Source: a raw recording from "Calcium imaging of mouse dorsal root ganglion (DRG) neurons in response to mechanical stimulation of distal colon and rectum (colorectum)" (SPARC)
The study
The authors image whole DRGs, still connected to the colorectum ex vivo, to characterise the mechanical and chemical sensitivity of colorectal sensory neurons and where they lie in thoracolumbar and lumbosacral ganglia.

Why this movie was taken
It is one of many recordings across mice, ganglia and stimuli, not chosen for what it shows. It films the S1 DRG of a female mouse, 15.7 weeks, saline group. VGLUT2 sensory neurons express GCaMP6f (brighter when calcium rises); only a small share of a ganglion's neurons serve the colon. The stimulus, read from the file name, is probably graded colorectal distension (15 to 60 mmHg); onset times are not recorded. Top: widefield fluorescence, reduced in size. Bottom: same field, aligned, each spot's rise over baseline relative to its surroundings (black none, white 4%), lightly smoothed in space and time. It hides field-wide changes; focus shifts, movement or debris can light it up, and rings or crescents are probably dust. 175 frames, about 0 to 35 s (timed from this mouse's other recordings), one in 12 of 2100 kept, so brief events can be missed. Scale unknown.

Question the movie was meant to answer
Do any neurons in this ganglion change their calcium signal during the recording, and if so which, when and for how long?

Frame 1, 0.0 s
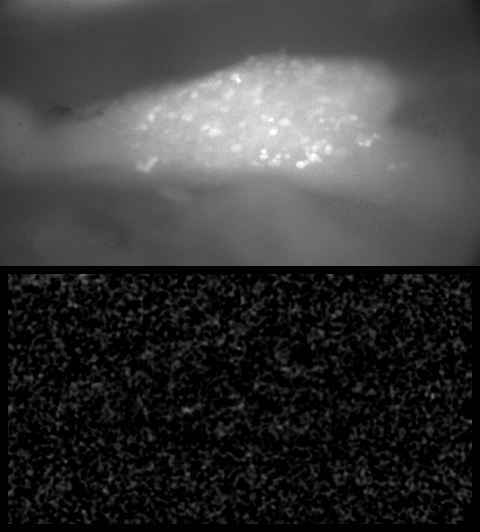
The S1 ganglion holds the cell bodies of sensory neurons whose single axon splits, one branch running out to the periphery and the other into the spinal cord. The swollen, cell-packed body tapers at both ends into what are probably the nerve and root, and its VGLUT2 neurons appear as scattered round somata, crowded along one edge. In a colonic afferent, wall stretch should open mechanically gated channels in the endings. The spikes then travel to the ganglion and, where they invade the soma, open voltage-gated calcium channels, so GCaMP6f brightens within a fraction of a second and fades more slowly as calcium is pumped out or buffered. Distension, if that is the stimulus, therefore asks which few of these cells serve the bowel and at what pressure they fire; most, supplying other tissues, should stay silent.

At this moment the ganglion looks to be at rest. The brightest somata differ from their neighbours in resting GCaMP6f signal, which may reflect more indicator, higher resting calcium, poorer health or a shallower position, and is not evidence of firing. The rise map shows only fine speckle inside and outside the ganglion, and its slightly brighter flecks are too faint to call a neuronal response.

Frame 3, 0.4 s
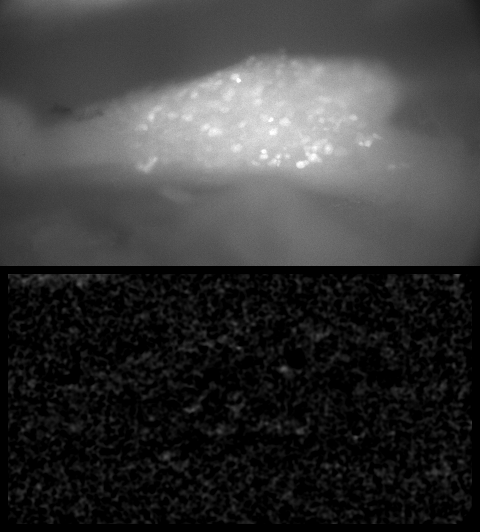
The ganglion still looks at rest: no VGLUT2 soma shows a clear calcium rise over these 0.4 s. A few faint flecks within the cell-packed body stay in nearly the same place, including one in its central upper part and an elongated one toward the tapering end, so they may be more than random speckle. They are still far below the top of the 4% scale, do not grow steadily, and do not fill a round, soma-sized area as calcium entering a firing cell body should. Slight tissue movement or focus drift against bright somata probably explains them, though weak activity in a deep, blurred neuron cannot be excluded. A similarly faint patch also brightens outside the ganglion, where there are no sensory cell bodies, showing that non-neuronal changes reach this size.

The finer speckle is dimmer than at the start, probably because of the smoothing in time, and does not mean that the neurons have become quieter.

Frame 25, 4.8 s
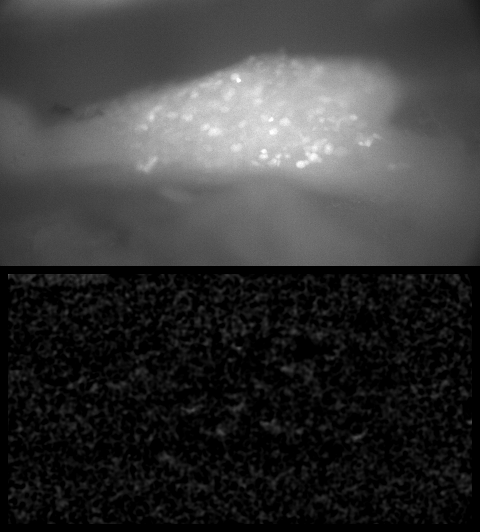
The ganglion stays quiet: over these 4.4 s no VGLUT2 soma shows a calcium rise that stands clear of the background. The faint flecks noted earlier persist at about the same places, including the elongated one toward the tapering end, and merely flicker. A burst of spikes should brighten a whole soma quickly and then fade as calcium is cleared, whereas these remain thin slivers with no onset or decay. That strengthens the case for dust or slight tissue displacement, although weak, steady activity in a deep neuron is still possible.

This silence fits a resting ganglion, since most sensory neurons fire little without a stimulus. It cannot tell us whether distension has begun: the bowel may still be slack, the pressure may be below threshold, or the responsive colonic afferents may be out of focus. Single spikes may also raise somatic calcium too little or too briefly to register.

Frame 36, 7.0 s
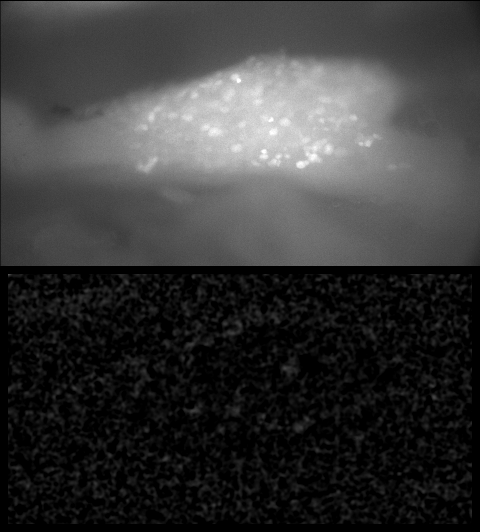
The ganglion remains at rest: over these 2.2 s no VGLUT2 soma shows a calcium rise that stands clear of the background. The thin flecks within the cell-packed body are slightly stronger together at about 5.6 s and weaker by 7.0 s, and a faint band well outside the ganglion also comes and goes over this period. Separate neurons could brighten together if they shared an input, but tissue with no sensory somata should not join them. The pattern therefore points further toward a small shift of the whole preparation, perhaps from bath flow or bowel movement, rather than firing.

The faint patch beside the bright somata along the crowded edge at 7.0 s is no stronger than this flicker. It would have to grow and fill a soma over the coming frames to count as a response. If the colorectum is already being stretched, no afferent resolved here has yet answered with a detectable burst.

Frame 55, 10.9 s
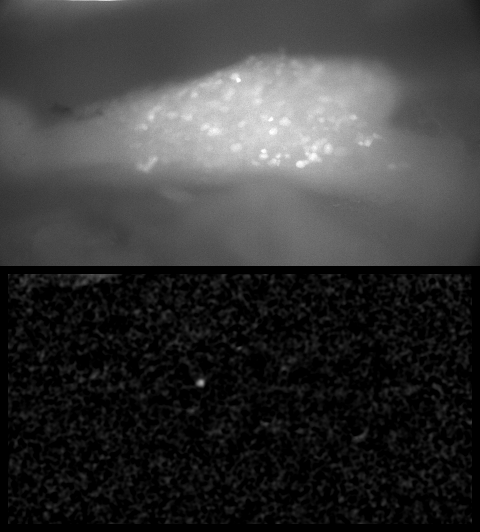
One VGLUT2 neuron has probably begun to fire, the first convincing calcium rise in this ganglion. A compact, round spot appears in the cell-packed body, on the side toward the longer taper. After a flicker at the same place at about 7.6 to 8.0 s, too faint to count alone, it rises from about 8.9 s, is plain by 9.7 s and peaks at 10.7 s, holding most of that level at 10.9 s while nearby somata stay flat. It lies in a dim gap between visible somata, so a bright resting GCaMP6f signal did not mark the cell that would respond. A rise building over nearly two seconds suggests repeated spikes, each letting in calcium faster than the soma clears it. The rise of about 2% may understate the response, because out-of-focus light dilutes it.

The preparation was pulled slightly to one side from about 6.8 s and slips back at 10.7 to 10.9 s, when tissue at the field's edge also brightens. The spot keeps growing while that displacement is constant, so movement alone does not make it. The pull itself could come from the bowel being distended, which would suit a colonic afferent answering stretch, but with no recorded onset, spontaneous firing remains possible.

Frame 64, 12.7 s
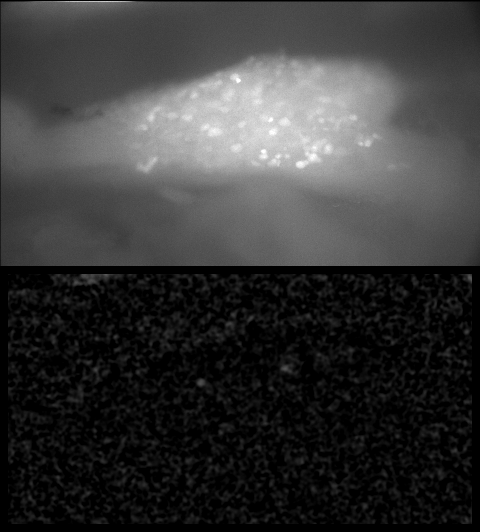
The neuron that brightened has stopped or slowed its firing, and its calcium has fallen back. Its spot weakens by 11.3 s and is almost lost by 11.7 to 11.9 s, a fade of about a second, as expected when spiking stops and the soma clears calcium. The fade begins just as the preparation slips back to its starting position. A fainter signal returns at the same place from about 12.3 s and strengthens to 12.7 s, as the preparation is pulled aside again. Firing that stops when the pull relaxes and restarts when it returns would suit an ending driven by the same mechanical event, perhaps distension of the attached bowel.

Movement also complicates the reading. Several thin slivers brighten together across the ganglion between 11.3 and 11.7 s, when the tissue is back where it began, and they are not neurons. A focus change could have altered the neuron's signal too, although the sharpness of the other somata hardly changes. A broader, weak patch nearer the middle of the cell-packed body also appears by 12.5 s. It may be a deeper neuron starting to respond, but it lies close to an earlier flickering fleck and remains only a candidate.

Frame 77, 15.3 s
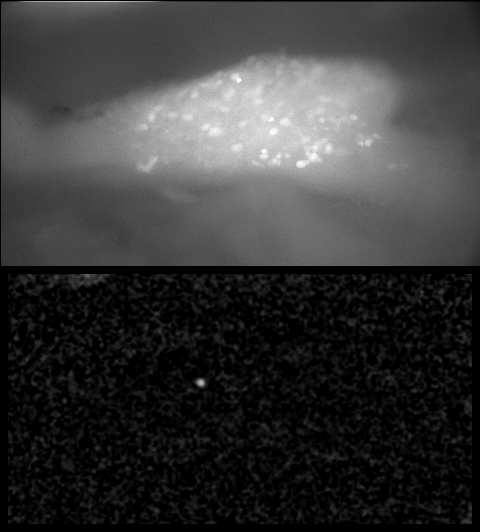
The same VGLUT2 neuron has resumed firing, and this time its calcium stays raised for more than 2 s. Its round, soma-sized spot climbs from 12.7 to 13.5 s, sags at 14.1 to 14.5 s without being lost, then recovers to its strongest level yet by 14.9 s and holds there at 15.3 s. A sustained but uneven level suggests continuing spikes whose rate waxes and wanes, so calcium enters again before the soma has cleared it. The fade at 11.7 s now looks more like a pause in a longer discharge than the end of one short burst.

The candidate nearer the middle of the ganglion stretches into a streak, weakens and is gone by 15.3 s, which favours tissue movement over a second neuron. Because the active soma stays bright as that streak disappears, movement is a poor explanation for its signal. One cell firing among silent neighbours fits a sparse colonic afferent held under stretch, but ongoing spontaneous discharge would look the same.

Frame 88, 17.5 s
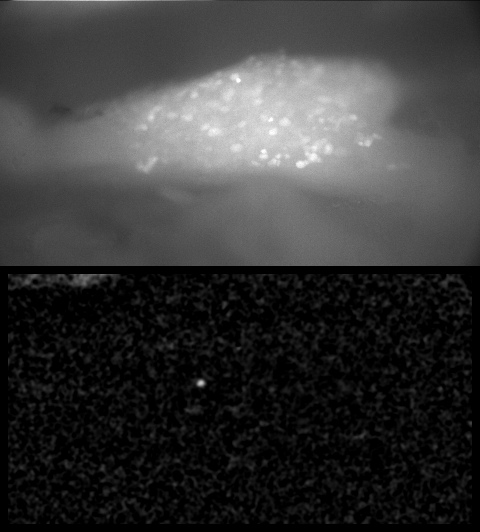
The same VGLUT2 neuron is still firing, in surges rather than at a steady rate. Its somatic calcium holds to 15.7 s, drops sharply by 16.1 to 16.3 s without reaching background, then climbs through 16.5 and 16.7 s to its strongest level so far at 17.1 s, before easing by 17.5 s. The likely cause of the dip is a brief lull in spiking, during which the soma clears calcium, followed by a renewed burst. The preparation hardly moves during that dip, so it belongs to the cell rather than to displacement. Dips at about 11.9, 14.1 to 14.5 and now 16.1 to 16.3 s suggest recurring lulls, though the sampling is too sparse to establish a rhythm.

The easing at 17.5 s is different. It begins as the preparation, pulled aside since about 12.5 s, slips back at 17.3 s and tissue at the field's edge brightens. The earlier fade also began with such a slip. Either the neuron and the movement share a cause, such as bowel stretch being released, or a focus change is trimming the signal. No second neuron joins convincingly; a faint smudge beside the active cell at 17.5 s is near flicker level.

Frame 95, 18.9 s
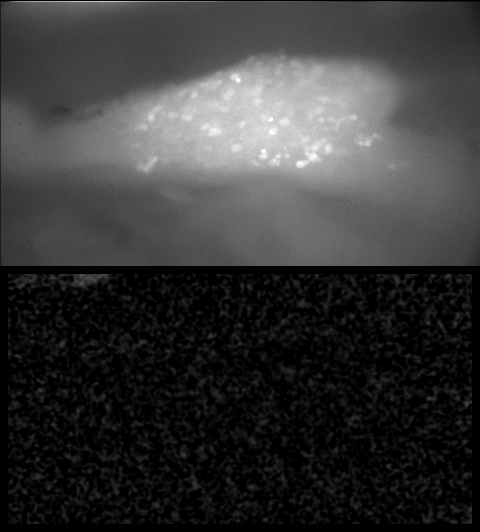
The firing neuron has fallen silent or nearly so, and its soma is clearing the calcium it had accumulated. Its spot dims step by step from 17.5 s through 17.7 and 17.9 s, is faint at 18.1 s and nearly lost in the background by 18.5 s, with at most a trace back at 18.9 s. The preparation slipped back to its starting position within about 0.2 s at 17.3 s and then stayed still, whereas the soma went on fading smoothly for more than a second. A focus jump should have dimmed it at once, so this graded decline looks like GCaMP6f reporting the end of spiking as pumps and buffers lower somatic calcium. Loss of drive when a pull on the bowel relaxes would explain why the fade starts with the slip.

The cell has now been active intermittently for about 9 s. An earlier pause, around 11.9 s, also followed a slip back and ended when the preparation was pulled aside again, so this could be another lull, or the end of the discharge if the stretch has been released or the ending has adapted. The smudge beside it breaks into faint streaks and vanishes, so it was probably not a second neuron.

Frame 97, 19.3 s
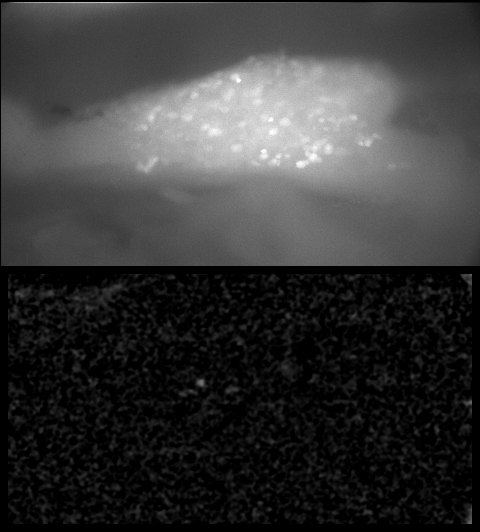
The VGLUT2 neuron has resumed firing after a lull of less than a second. A compact signal is at most a trace at 18.9 s, is clear at 19.1 s and strengthens by 19.3 s, at the same site toward the longer taper. Renewed spikes would be reopening somatic calcium channels faster than pumps can clear the calcium. The fade at 18.5 s was therefore another pause, not the end of the discharge.

The preparation is pulled aside again over the same 0.4 s, which is why thin streaks flank the spot and tissue outside the ganglion changes. The return at 12.5 s came with a similar pull. Movement could in principle help reveal this soma, but almost no other place in the ganglion brightens so much with displacement. A shared cause is therefore more likely: whatever tugs the ganglion, perhaps renewed distension of the attached bowel, also drives this cell. A spontaneously bursting cell would have to restart by chance each time the tissue moved. A faint, diffuse patch nearer the middle of the ganglion is too weak to count as a second neuron.

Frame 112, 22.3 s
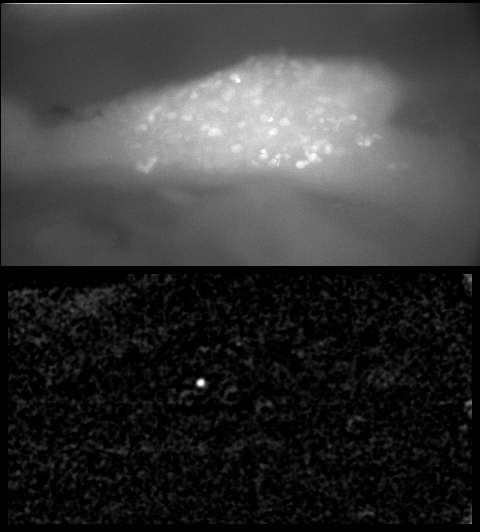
The VGLUT2 neuron is firing again, and more intensely, so calcium is entering its soma faster than pumps and buffers remove it. Its calcium stays modestly raised from 19.3 to 20.9 s, then climbs through 21.3 and 21.7 s until, at 22.3 s, the whole compact spot approaches the top of the 4% scale. The likely sequence is low-rate spiking followed by about a second of accelerating discharge. The doubtful return at 19.1 to 19.3 s now looks real, and the silence around 18.5 s was a pause.

The thin streaks beside the soma persist but do not grow with it, and the ganglion's other bright somata barely change, so movement may have distorted the spot at 20.9 s but cannot easily explain this selective rise. The faint arcs elsewhere are not soma-filling responses. Rising pressure recruiting more spikes from a colonic afferent would fit, but so would a stronger spontaneous burst. No second neuron convincingly joins.

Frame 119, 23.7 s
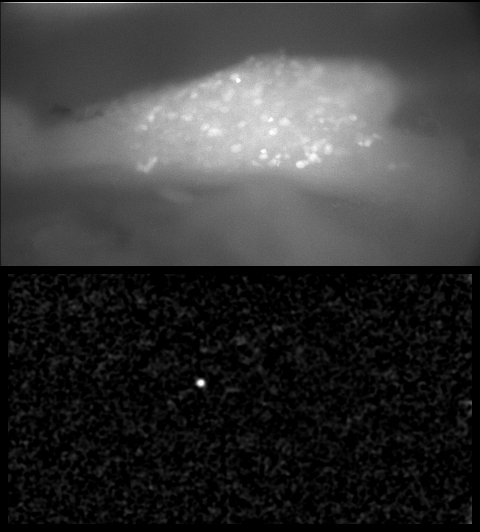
The same VGLUT2 neuron keeps firing, and the surge has become a plateau. Its soma stays close to the top of the 4% scale from 22.3 to 23.7 s without a visible dip, the longest uninterrupted strong signal so far. Earlier lulls let somatic calcium fall within about half a second to a second, so holding this level probably takes continuing spikes, with calcium entry roughly matching removal by pumps and buffers. Because the map nears its ceiling, modest waxing and waning of the firing rate could be hidden.

The thin arcs beside the soma and the weak brightening of tissue outside the ganglion largely disappear between 23.5 and 23.7 s, as the preparation apparently settles back, yet the neuron's signal hardly changes. That is strong evidence that this signal is not produced by movement. Neighbouring somata remain flat, and no second neuron joins. Sustained discharge would suit a colonic afferent under maintained stretch, but prolonged spontaneous firing remains possible.

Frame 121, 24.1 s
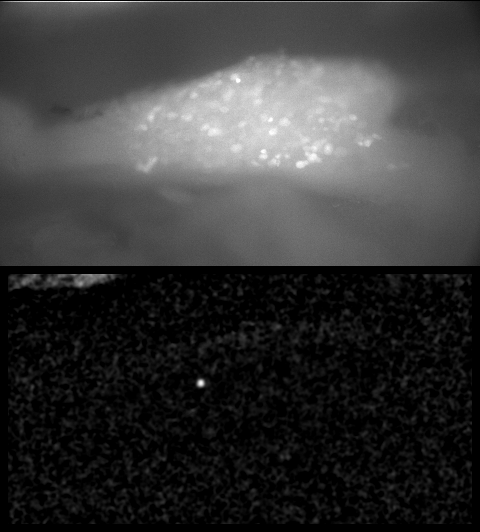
The VGLUT2 neuron is still firing, perhaps slightly less intensely, so its calcium plateau now spans about 1.8 s. The soma stays near the top of the scale at 23.9 s and looks a little dimmer and smaller at 24.1 s. If this easing is real, calcium removal is just beginning to outpace entry as spiking slows. However, a decline this small could also come from a slight focus change, and only a continuing fade would mark another lull.

A broad patch well outside the ganglion brightens abruptly at 23.9 s and persists. It lies over blurred tissue at the field's edge and comes with a small shift of the preparation, so it is probably displacement rather than calcium in neurons. A faint haze along the ganglion's nearer margin at 24.1 s has no soma-sized shape and probably shares that cause. The active cell stays fixed throughout, and no second neuron joins it.

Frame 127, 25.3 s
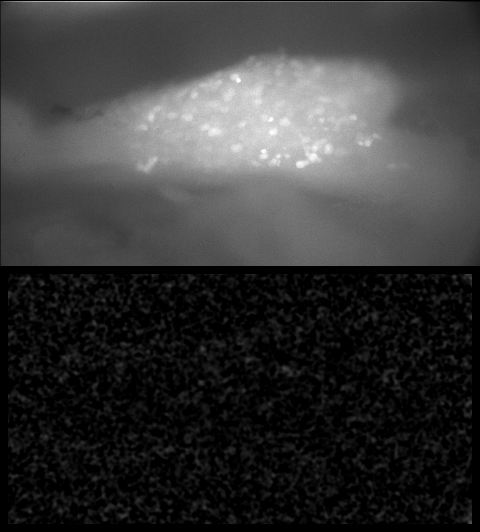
The VGLUT2 neuron has stopped firing, or nearly so, and its soma has cleared the calcium built up during the plateau. Its signal falls at every step from 24.1 s, is only faint by 24.7 s, and is close to background from about 24.9 s through 25.3 s. The easing seen at 24.1 s was therefore the start of a real decline. A smooth fall over about a second, without a sustained rebound, resembles the fade before 18.5 s and suggests that spiking ended fairly abruptly, leaving pumps and buffers to restore resting calcium.

The decline again follows a return of the preparation, which slipped back in steps from 23.7 s and is at its starting position by 24.9 s. This is the third such pairing, after those at 10.9 and 17.3 s, so released stretch is a better candidate than a chance pause, although nothing here records pressure. The patch outside the ganglion and the haze along its margin follow the tissue's position and are gone by 25.3 s. The whole discharge, with pauses, has lasted about 16 s since 8.9 s. Earlier lulls ended within a second, when the tissue was pulled again, so the next moments matter. No other neuron responds.

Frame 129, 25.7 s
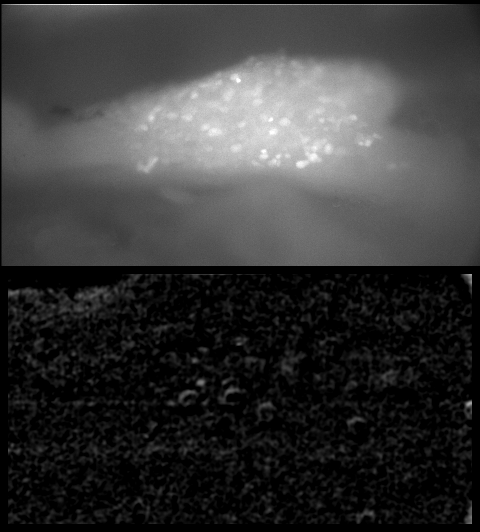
The VGLUT2 neuron is probably firing again. A small, compact signal appears at 25.5 s at its usual site toward the longer taper and is slightly stronger at 25.7 s, at less than half the earlier plateau. The silence lasted only about half a second, and a few renewed spikes are beginning to reload the soma with calcium, as after the pauses near 11.9 and 18.7 s.

The whole preparation jumps at 25.5 s, farther than at any time before, and stays displaced. Similarly curved crescents appear together across the ganglion, along with bands at the field's edge, as expected when tissue moves beneath fixed dust; they are not neurons recruited together. Such a jump could in principle create a small spot, but this one is round and sits on the same soma rather than forming an arc. The neuron also restarted when the tissue was pulled at 12.5 and 19.1 s. A tug from the attached bowel as it is distended or contracts would explain both the movement and the firing; bath flow would not readily explain the firing. No second neuron convincingly responds.

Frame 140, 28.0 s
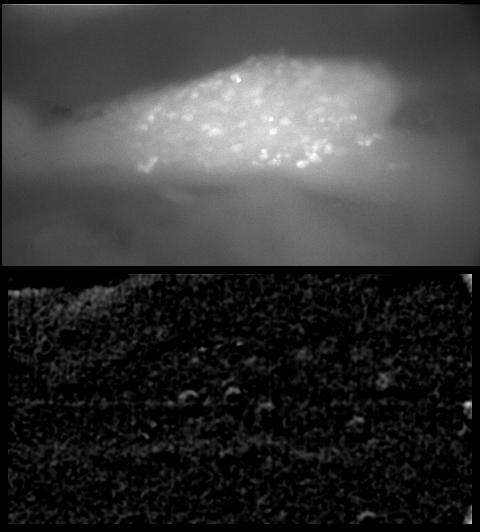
The VGLUT2 neuron has gone quiet again, with its soma back at resting calcium for the longest stretch since it first fired. The small signal at its usual site fades by 26.1 s, is almost gone by 26.6 s and is absent from 27.2 through 28.0 s, whereas earlier lulls ended within about a second. The preparation stays fully displaced, and the crescents created by the shift at 25.5 s persist almost unchanged as the spot vanishes. Displacement therefore cannot have produced the spot, which was most likely a burst of spikes lasting about half a second, followed by clearance.

This silence differs from the earlier ones, which came when the tissue slipped back. If the pull comes from distension and is still being held, the ending has answered only its onset, as an adapting ending would, or it has been left refractory by the strong discharge before. A pause in spontaneous bursting remains possible. The tissue outside the ganglion brightens slowly and diffusely, probably through continued drift, and a few small flecks elsewhere only flicker. No other neuron responds.

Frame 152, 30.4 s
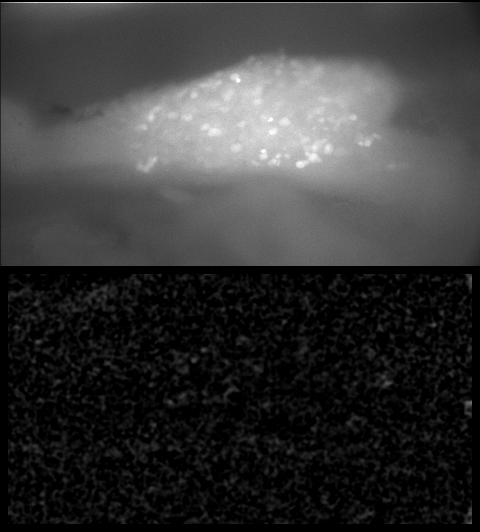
The VGLUT2 neuron fires once more, briefly and weakly, before falling silent. Its soma is at resting calcium until about 28.6 s, brightens by 28.8 s, peaks at 29.0 s as a compact spot at its usual site, and fades through 29.4 s to background by about 30 s. The peak is about a third of the earlier plateau, and the quick rise and slower fade suit a few spikes followed by calcium clearance. The preceding quiet, about 2 s, was therefore a long lull rather than the end of the discharge.

The preparation stays displaced and nearly still through this burst, and the crescents beside the soma barely change, so movement does not explain it. An ending that fires only occasionally while a stretch is held would fit, as would a stray spontaneous burst. The preparation slips back between 30.0 and 30.4 s, when the crescents, the small flecks toward the longer taper and the brightening outside the ganglion all weaken sharply. Somatic calcium in separate neurons should not fall in unison with tissue that holds no sensory somata, so displacement explains those better than firing. The neuron is already silent by then, and no other neuron responds.

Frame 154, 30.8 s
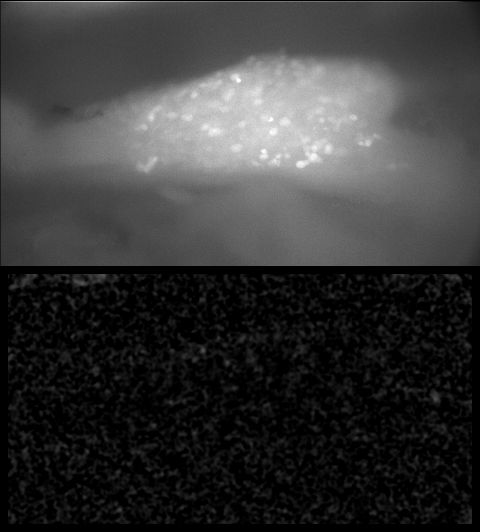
The ganglion is back at rest: the VGLUT2 neuron that fired earlier is silent, with no soma-sized signal at its usual site since its brief burst at 29.0 s faded at about 30 s. That is only about a second of silence, no longer than its earlier lulls, so it does not yet show that the discharge is over. The remaining faint crescents and flecks in the cell-packed body weaken further by 30.6 s, as expected if the tissue is settling after its slip at 30.4 s. One tiny fleck near the ganglion's margin persists through 30.8 s, but it neither grows nor fills a soma.

The weak patches that appear or shift now lie outside the ganglion, at the field's edge and beyond the blunter end, where sensory somata are not expected, so they are probably residual movement. With so little displacement left to hide or mimic a response, this is a cleaner view of a quiet ganglion. Firing too sparse to load a soma with detectable calcium would still be missed.

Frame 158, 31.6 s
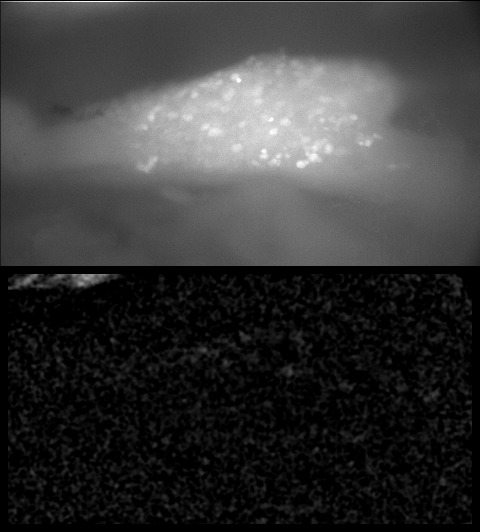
The ganglion stays at rest: the VGLUT2 neuron that fired earlier shows no calcium rise, and its silence since the burst at 29.0 s faded now reaches about 2 s. A tiny fleck on the side toward the longer taper at 31.2 s is gone by 31.4 s, so it cannot be separated from flicker. The longer the soma holds resting calcium with the preparation back near its starting position, the better the evidence that its discharge has ended, although the cause remains open.

The one clear change lies well outside the ganglion, where blurred tissue at the field's edge brightens from 30.8 to 31.2 s and then holds. No sensory somata are expected there, so this is probably bowel or connective tissue moving, or a focus drift. Inside the ganglion, a faint diffuse band near the margin comes and goes, and a weak spot appears near the centre at 31.4 to 31.6 s. That spot barely exceeds the speckle, so it is only a candidate for a second neuron unless it grows.

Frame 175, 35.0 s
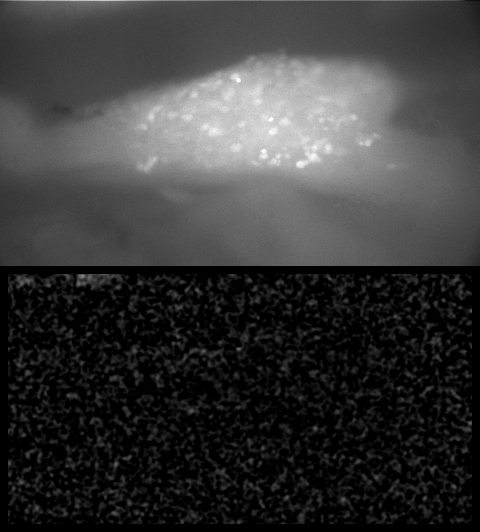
The ganglion ends the recording at rest: the VGLUT2 neuron that fired earlier stays silent through 35.0 s, so its soma has held resting calcium for about 5 s since its last burst faded. That is more than twice its longest earlier lull, so the discharge had probably ended. The weak central spot seen at 31.6 s does not grow into a soma-sized rise, so it gave no sign of being a second neuron.

A faint, diffuse band along the ganglion's margin persists from 32.2 to 34.4 s, then fades by 35.0 s as the tissue at the field's edge dims. This shared change suggests displacement rather than firing. The stronger speckle at the end, as at the start, probably reflects less smoothing in time.

Overall, one neuron responded convincingly, in bursts from about 8.9 to 24.9 s, strongest near 22 to 24 s, with shorter bursts at about 25.5 to 26.4 s and 28.8 to 29.4 s. Its first three periods of firing ended as the preparation slipped back, and three restarts came as it was pulled aside. That link and the sparseness fit a colonic afferent, but without a pressure record, another stretched tissue or spontaneous firing cannot be excluded.

